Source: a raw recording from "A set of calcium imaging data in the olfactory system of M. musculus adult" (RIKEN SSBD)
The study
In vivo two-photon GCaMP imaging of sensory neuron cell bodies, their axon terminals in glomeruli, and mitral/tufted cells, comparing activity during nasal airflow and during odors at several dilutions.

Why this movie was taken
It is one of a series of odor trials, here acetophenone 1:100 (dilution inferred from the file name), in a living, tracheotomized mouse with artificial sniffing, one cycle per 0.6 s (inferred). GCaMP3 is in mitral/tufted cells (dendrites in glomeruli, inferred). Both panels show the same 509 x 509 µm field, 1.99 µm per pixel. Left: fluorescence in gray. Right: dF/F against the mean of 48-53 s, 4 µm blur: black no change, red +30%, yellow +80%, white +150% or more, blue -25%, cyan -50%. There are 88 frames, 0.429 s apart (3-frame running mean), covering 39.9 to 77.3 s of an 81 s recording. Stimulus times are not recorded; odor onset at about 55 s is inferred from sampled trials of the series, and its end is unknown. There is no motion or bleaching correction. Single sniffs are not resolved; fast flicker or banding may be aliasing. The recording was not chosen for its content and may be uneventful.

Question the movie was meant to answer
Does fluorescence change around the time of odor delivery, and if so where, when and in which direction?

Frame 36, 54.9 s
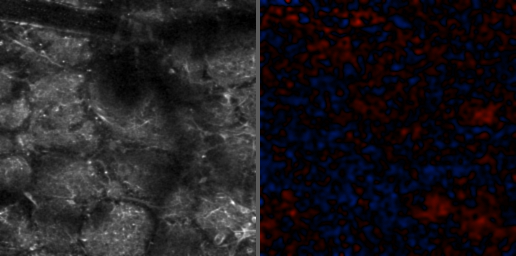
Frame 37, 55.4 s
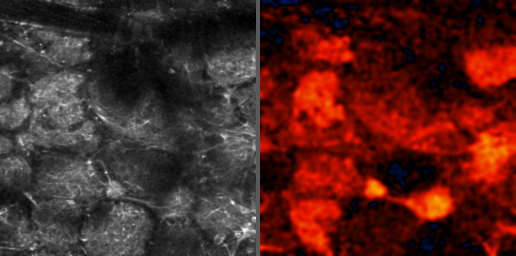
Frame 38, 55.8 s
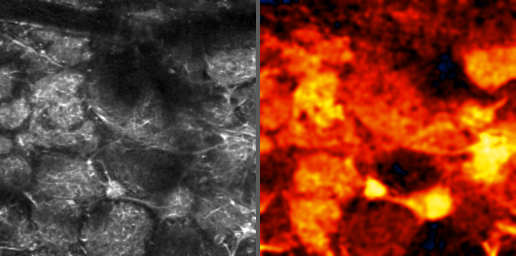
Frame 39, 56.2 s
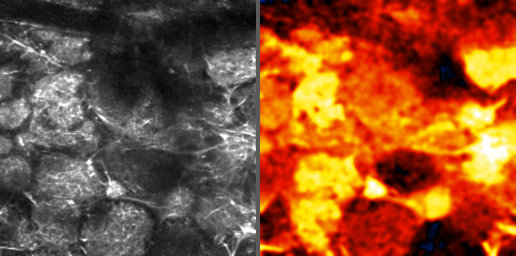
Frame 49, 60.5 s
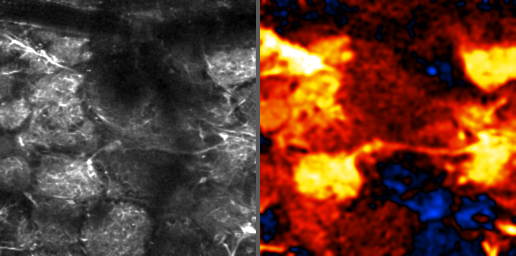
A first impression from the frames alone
An onset-only unit fires for about a second and then shuts off below baseline. This unit is among the earliest and strongest at 55.4 s, levels off by 56.2 s, collapses by about 57.1 s and is negative by 58.4 s, while other glomeruli stay active for 10 s. The patch and connecting process follow it slightly later. Fast adaptation, strong lateral inhibition and depolarisation block of a high-affinity sensory input are all consistent. Such a glomerulus would report odor arrival rather than presence.

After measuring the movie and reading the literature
A smell-sensing spot fires first, then quits
In three of three repeats of one strong smell in one mouse, a small spot in the brain's smell centre responded slightly ahead of its neighbours and was almost back to rest about three seconds later while many of them stayed active for about ten; why it stops was not tested.

The tests that would settle the mechanism could not be run: there was no weaker odor, blank, sensory-terminal movie or drug. What follows is a response in one glomerulus of one mouse, seen in three of three trials with the same odor.

Acetophenone drives much of this field, many glomeruli for more than ten seconds. One small glomerulus near the bottom peaks within about a second, at +1.3, +2.1 and +2.5 dF/F, and falls below a tenth of its peak by 57.5 to 58.4 s, roughly three seconds after onset. Its width at half height is 1.4 to 1.6 s, against 9.6 to 11.6 s for sustained glomeruli. Motion, duplicated frames and saturation do not explain this, and a running mean would lengthen such an event, not shorten it.

It also starts early, but less strikingly than it looks. Its rows are scanned late in each frame, and half-rise favours brief responses. After correcting for scan time it is first of thirteen regions in three of three trials, about 0.24 to 0.30 s ahead of the typical responding pixel, yet only 0.1 to 0.3 frame ahead of the next region. The frame before the general onset is clearly raised in two of three trials, and not in the main one.

Several measurements go against the first description. Fluorescence falls clearly below the surround in one trial of three and is reversed in another. The main trial's deep undershoot partly reflects a brighter baseline. The connected patch fades more slowly and does not share the glomerulus's resting fluctuations. Other regions are brief too, forming a continuum.

The cause is inference. The glomerulus falls about as fast as sustained glomeruli do when odor ends, as if its drive were withdrawn, although indicator decay and averaging make this weak evidence. Adapting sensory input is the leading account, about 50%, because glutamate imaging found input that adapts more at stronger odor, with mitral/tufted calcium following it (PMC8059884). Bulbar inhibition is a serious rival, about 33%. Depolarisation block cannot be separated from receptor adaptation.

I tested the wider idea, that early glomeruli stop early. It holds weakly across all thirteen regions, but without this unit and its patch the correlation is not significant in any trial. No general rule is claimed. The source paper was not readable, and its Figure S4A-S4B may already plot this. Rapidly adapting glomeruli are known; this is another clear example.

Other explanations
1. Feed-forward, intraglomerular or lateral inhibition in the bulb, 0.33. For: the fall begins as the field peaks (frames 40-41); the region to the right dims during odor in 3 of 3 trials; undershoot exceeds the surround in the main trial; PMC11908152 links sensitive glomeruli to non-monotonic output explained in a model by inhibition. Against: surround-corrected undershoot small in trial 5 and reversed in trial 6; that paper says its decrease is not rapid adaptation.
2. Depolarisation block of sensory neurons: a sub-case of the 0.50, not separable. PMC7198493 shows near-silencing in OMP-null neurons while control neurons kept firing, weak support for a normal mouse. The predicted longer response at weaker odor could not be tested.
3. Selected cell or dendrite structure rather than the whole glomerulus, 0.10. For: patch and process resemble dendrites. Against: the responding area is about 70 x 60 um with glomerular texture.
4. Brief odor pulse reaching only this glomerulus, 0.03. Against: neighbours are driven to about 67 s.
5. Processing artefact, 0.02 for the brief response. Motion 0.2 px or less, no duplicates, about 0.1% saturation. The running mean widens events and spreads onset by one frame; it cannot shorten a 10 s response. Raster timing and half-rise did inflate the lead, and baseline choice and background did affect undershoot depth. The excerpt (39.9-77.3 s) covers the whole event.
Remainder, about 0.02: other.

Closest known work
Nearest opened: PMC8059884 (passages). Same: mouse glomeruli, mitral/tufted dendrites, 2 Hz inhalation, highly adapting glomeruli beside sustained ones, more adaptation with concentration, calcium matching glutamate. Differs: glutamate and jRGECO1a sensors, 4 s odor. Left as new: only that one early glomerulus is also among the briefest here, in one mouse.
PMC8474650 (opened, passages): output adapts more than input and is heterogeneous; repeated pulses 6 s apart, not decay within one pulse.
PMC11908152 (opened, passages): sensitive glomeruli are more non-monotonic; amplitude versus concentration, not rapid adaptation.
PMC5890244 (opened, passages): M72 mitral/tufted cells give an early excitatory transient to the strongest ligand; acetophenone is an M72 ligand; spikes in the first sniff. Glomerulus identity here is unknown.
PMC3578271 (opened, passages): interneuron ON responses, a few switching to inhibited at high concentration.
PMC7198493 (opened, passages): sensory-neuron silencing without OMP.
PMC4672005 (opened, passages): mitral/tufted temporal profiles change with concentration and adaptation.
PMC6666444, Lecoq 2009, peripheral adaptation (tried, not open): known from title and citations only.
PMC6397952 (abstract only): cells signalling concentration change.

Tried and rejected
Motion, duplicate frames, saturation; colour-scale artefact (gray and decoded colour agree in shape, with lower colour peaks); chance (2 of 2 repeats). Raster timing as the whole cause of the early onset: rejected, but it inflated the lead. My first-draft claims of under 0.5% earlier pixels and of decay constants 0.2-0.9 s at odor offset: withdrawn. Stable unit-specific undershoot: rejected (1 of 3). Unique transient: rejected. Glomerulus and patch as one unit: not supported (r 0.10-0.14); process-glomerulus r 0.87, 0.44, 0.15, limited by noise. Onset rank predicts persistence: not supported beyond the unit. Unmixing the 3-frame mean: similar but noisier. A mistaken paper id returned a solar paper; the last search was refused.

